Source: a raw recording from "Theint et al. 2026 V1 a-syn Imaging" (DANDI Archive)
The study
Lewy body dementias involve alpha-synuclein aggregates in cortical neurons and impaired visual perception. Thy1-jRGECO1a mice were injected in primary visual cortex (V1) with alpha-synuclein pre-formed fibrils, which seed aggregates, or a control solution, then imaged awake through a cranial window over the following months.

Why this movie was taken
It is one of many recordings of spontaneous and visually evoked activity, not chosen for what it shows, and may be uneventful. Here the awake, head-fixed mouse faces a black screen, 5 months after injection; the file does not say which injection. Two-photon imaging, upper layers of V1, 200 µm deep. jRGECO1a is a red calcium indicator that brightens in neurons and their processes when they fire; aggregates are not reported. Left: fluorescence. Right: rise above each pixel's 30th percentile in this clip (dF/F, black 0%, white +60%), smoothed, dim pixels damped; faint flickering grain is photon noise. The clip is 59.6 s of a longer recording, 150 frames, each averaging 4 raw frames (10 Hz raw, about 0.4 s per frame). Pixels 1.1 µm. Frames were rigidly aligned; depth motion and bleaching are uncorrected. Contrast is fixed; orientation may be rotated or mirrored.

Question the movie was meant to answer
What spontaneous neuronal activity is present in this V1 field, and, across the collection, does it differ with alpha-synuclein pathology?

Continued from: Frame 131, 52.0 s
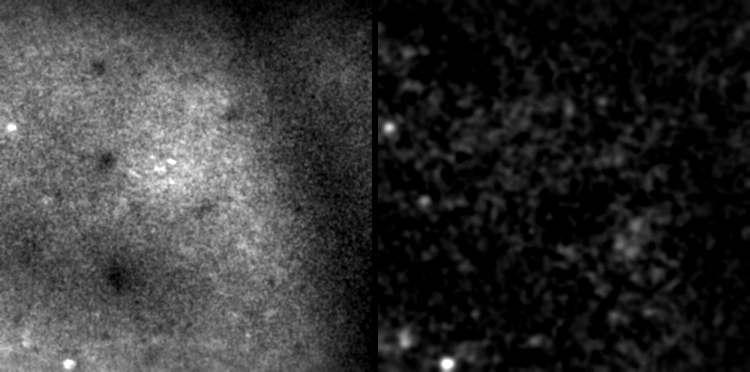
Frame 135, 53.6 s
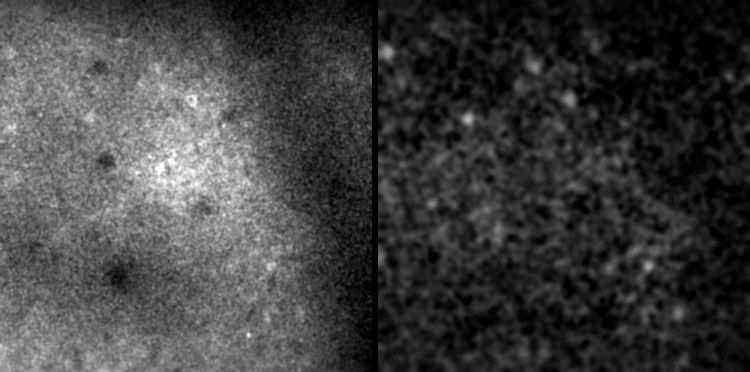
The lower-edge neuron or dendrite stops loading calcium and clears it. Its jRGECO1a signal is smaller at 52.4 s and nearly gone by 52.8 s, a fast fall that defocus could have steepened. The edge punctum's rise vanishes by 52.4 s, so I cannot count it as firing.

After the quiet point at 52.4 s, activity passes to other cells or processes. One on the neuropil patch's upper side appears at 52.8 s and persists, and by 53.6 s raw fluorescence shows a small ring there, probably a soma with a dark nucleus. Another, between the two upper dark spots, strengthens from 52.8 through 53.6 s, consistent with repeated spiking. A site on the lower flank and one at a far corner rise at 53.2 s and hold. One of the paired puncta brightens only at 52.8 s, perhaps briefly firing.

The diffuse signal climbs unevenly, but a dark spot below the patch sharpens by 53.6 s, so depth motion may contribute, and refocusing could reveal the ring.

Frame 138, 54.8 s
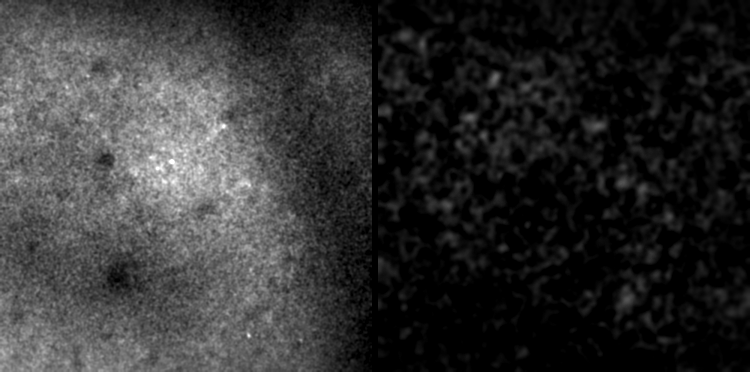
The V1 circuit's local bursts end, and activity falls back to near silence by 54.8 s. The neuron or dendrite between the two upper dark spots gives the clearest sequence: its jRGECO1a signal is strongest around 54.0 s, remains strong at 54.4 s and leaves only a trace in place at 54.8 s. A signal sustained for over a second before fading fits repeated spiking followed by calcium clearance. A lower-field site toward the flank rises by 54.0 s, holds at 54.4 s and nearly fades, probably another short burst.

The ring-like soma cannot be followed that way. It stays active at 54.0 s, then its ring and signal vanish together at 54.4 s, as the dark spot below the patch blurs and the punctum beside the patch-edge dark spot sharpens. The plane has probably shifted, so the soma may have left view rather than fallen silent.

The diffuse signal declines over the interval, consistent with weaker neuropil input, although the shift may contribute.

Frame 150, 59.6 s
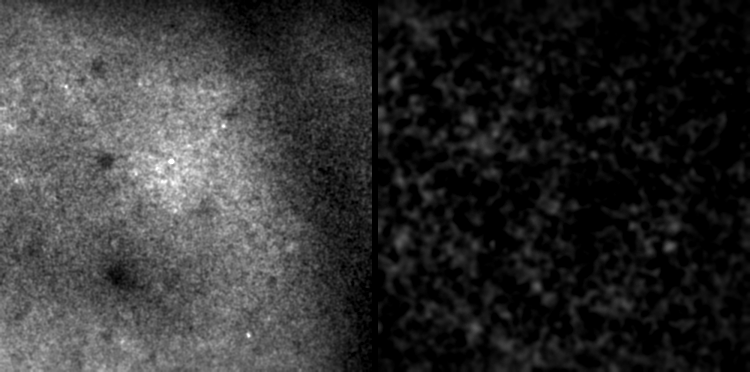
The V1 circuit ends the clip as it spent most of it, with weak bursts in a few neurons or dendrites and no sustained population event. A site near the lower flank is raised from 55.2 s, peaks at 56.0 s and fades after 56.4 s, while the diffuse signal stays low. At 56.4 s a compact jRGECO1a rise appears just below the paired puncta and is gone by 57.2 s, probably a short spike burst. A site near the lower corner holds from 56.4 to 57.2 s, then mostly fades, consistent with calcium entry and clearance.

The strongest event of this stretch comes at 57.6 s, when a structure right beside the pair rises by about 40%, in raw fluorescence too, and is gone by 58.0 s; the pair itself does not follow. One frame is limited evidence, but the selectivity favours a brief burst. At 58.8 s two neighbouring round structures beside the dim flank brighten, one of them at the spot that fired at 20.4 and 26.8 s. It remains weakly raised in place at 59.6 s. The punctum that brightens near the upper dark spot at 57.2 s is less certain.

Depth still wavers: puncta on the patch's upper side sharpen at 55.6 s without matching dF/F. The diffuse signal fluctuates weakly, its cause unresolved. This one field cannot link sparse firing to alpha-synuclein.

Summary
In this upper-layer V1 circuit, excitatory and inhibitory neurons normally keep spontaneous firing sparse. Spikes admit calcium and jRGECO1a brightens; its half-decay in this V1 was 110–180 ms under anaesthesia [PMC6181368], so signals lasting a second or more probably report continued spiking. For most of the minute, a few neurons or dendrites fired briefly and separately, between short near-silent spells (4.4, 22.4, 41.6, 45.2 and 54.8 s). The most active structure, one of a pair in the neuropil patch, rose in about ten episodes, most strongly at 2.4, 9.2–10.0, 18.4–20.0, 38.4 and 42.8 s; a flank site fired repeatedly too, most clearly at 26.8–28.0 s. Twice the field brightened nearly everywhere: for about two seconds around 18.0 s, and from 49.2 to 51.6 s, when diffuse signal stayed at 7–15% (usual level about 3%) and five to nine compact sites were active in most frames. The resting fine structure stayed nearly as sharp, so these were probably population-wide neuropil and cell activity rather than depth shifts. Smaller displacements did occur, for example at 52.0 s.

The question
The movie largely answers the first half. Spontaneous activity here is sparse, brief and mostly local, with one population episode of about 2.5 s and a shorter one before it: 4.4 and 54.8 s show the quiet state, 50.4 and 51.2 s the most active. Firing rates of single cells cannot be read off exactly, because focus wavers, many sites could be somata or dendrites, and weak rises are near the noise. The comparison with alpha-synuclein pathology is not answered at all: the injection is unknown, aggregates are unlabelled, and this is one field in one animal. In other work, fibril-seeded mice showed more spontaneous activity and synchrony in somatosensory cortex [PMC8643497], but neither can be judged here without a control. It needs motion-controlled event rates and synchrony compared across seeded and control mice.

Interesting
1. One of the paired structures repeatedly brightens without its partner (2.4, 9.2, 18.4, 38.4, 42.8, 46.8 s). The rises are centred on the same spot within about a micrometre, so I am confident it is the same member each time. The partner, about 16 µm away, never shows a clear rise; it may be a silent cell, or a resting deposit of indicator. Fast volumetric imaging could trace both.

2. The densest cluster of bursts (49.2–51.2 s) rides on a field-wide rise, and a site on the patch's lower flank joined both field-wide episodes. Arousal or movement may recruit V1 together, but confidence is low: in darkness, one study found excitatory V1 neurons largely unresponsive to running [PMC5030095]. Recording running and pupil size, with a calcium-insensitive second fluorophore, would separate drive from motion.

3. A tiny punctum near the lower edge is bright throughout but almost never shows dF/F. In other work, jRGECO1a accumulates in lysosomes in these mouse lines [PMC6181368]; lipofuscin or a resting process is also possible. I am confident of its flatness, not its identity. Spectral imaging, then lysosomal and phospho-synuclein staining of the same site, could test this.

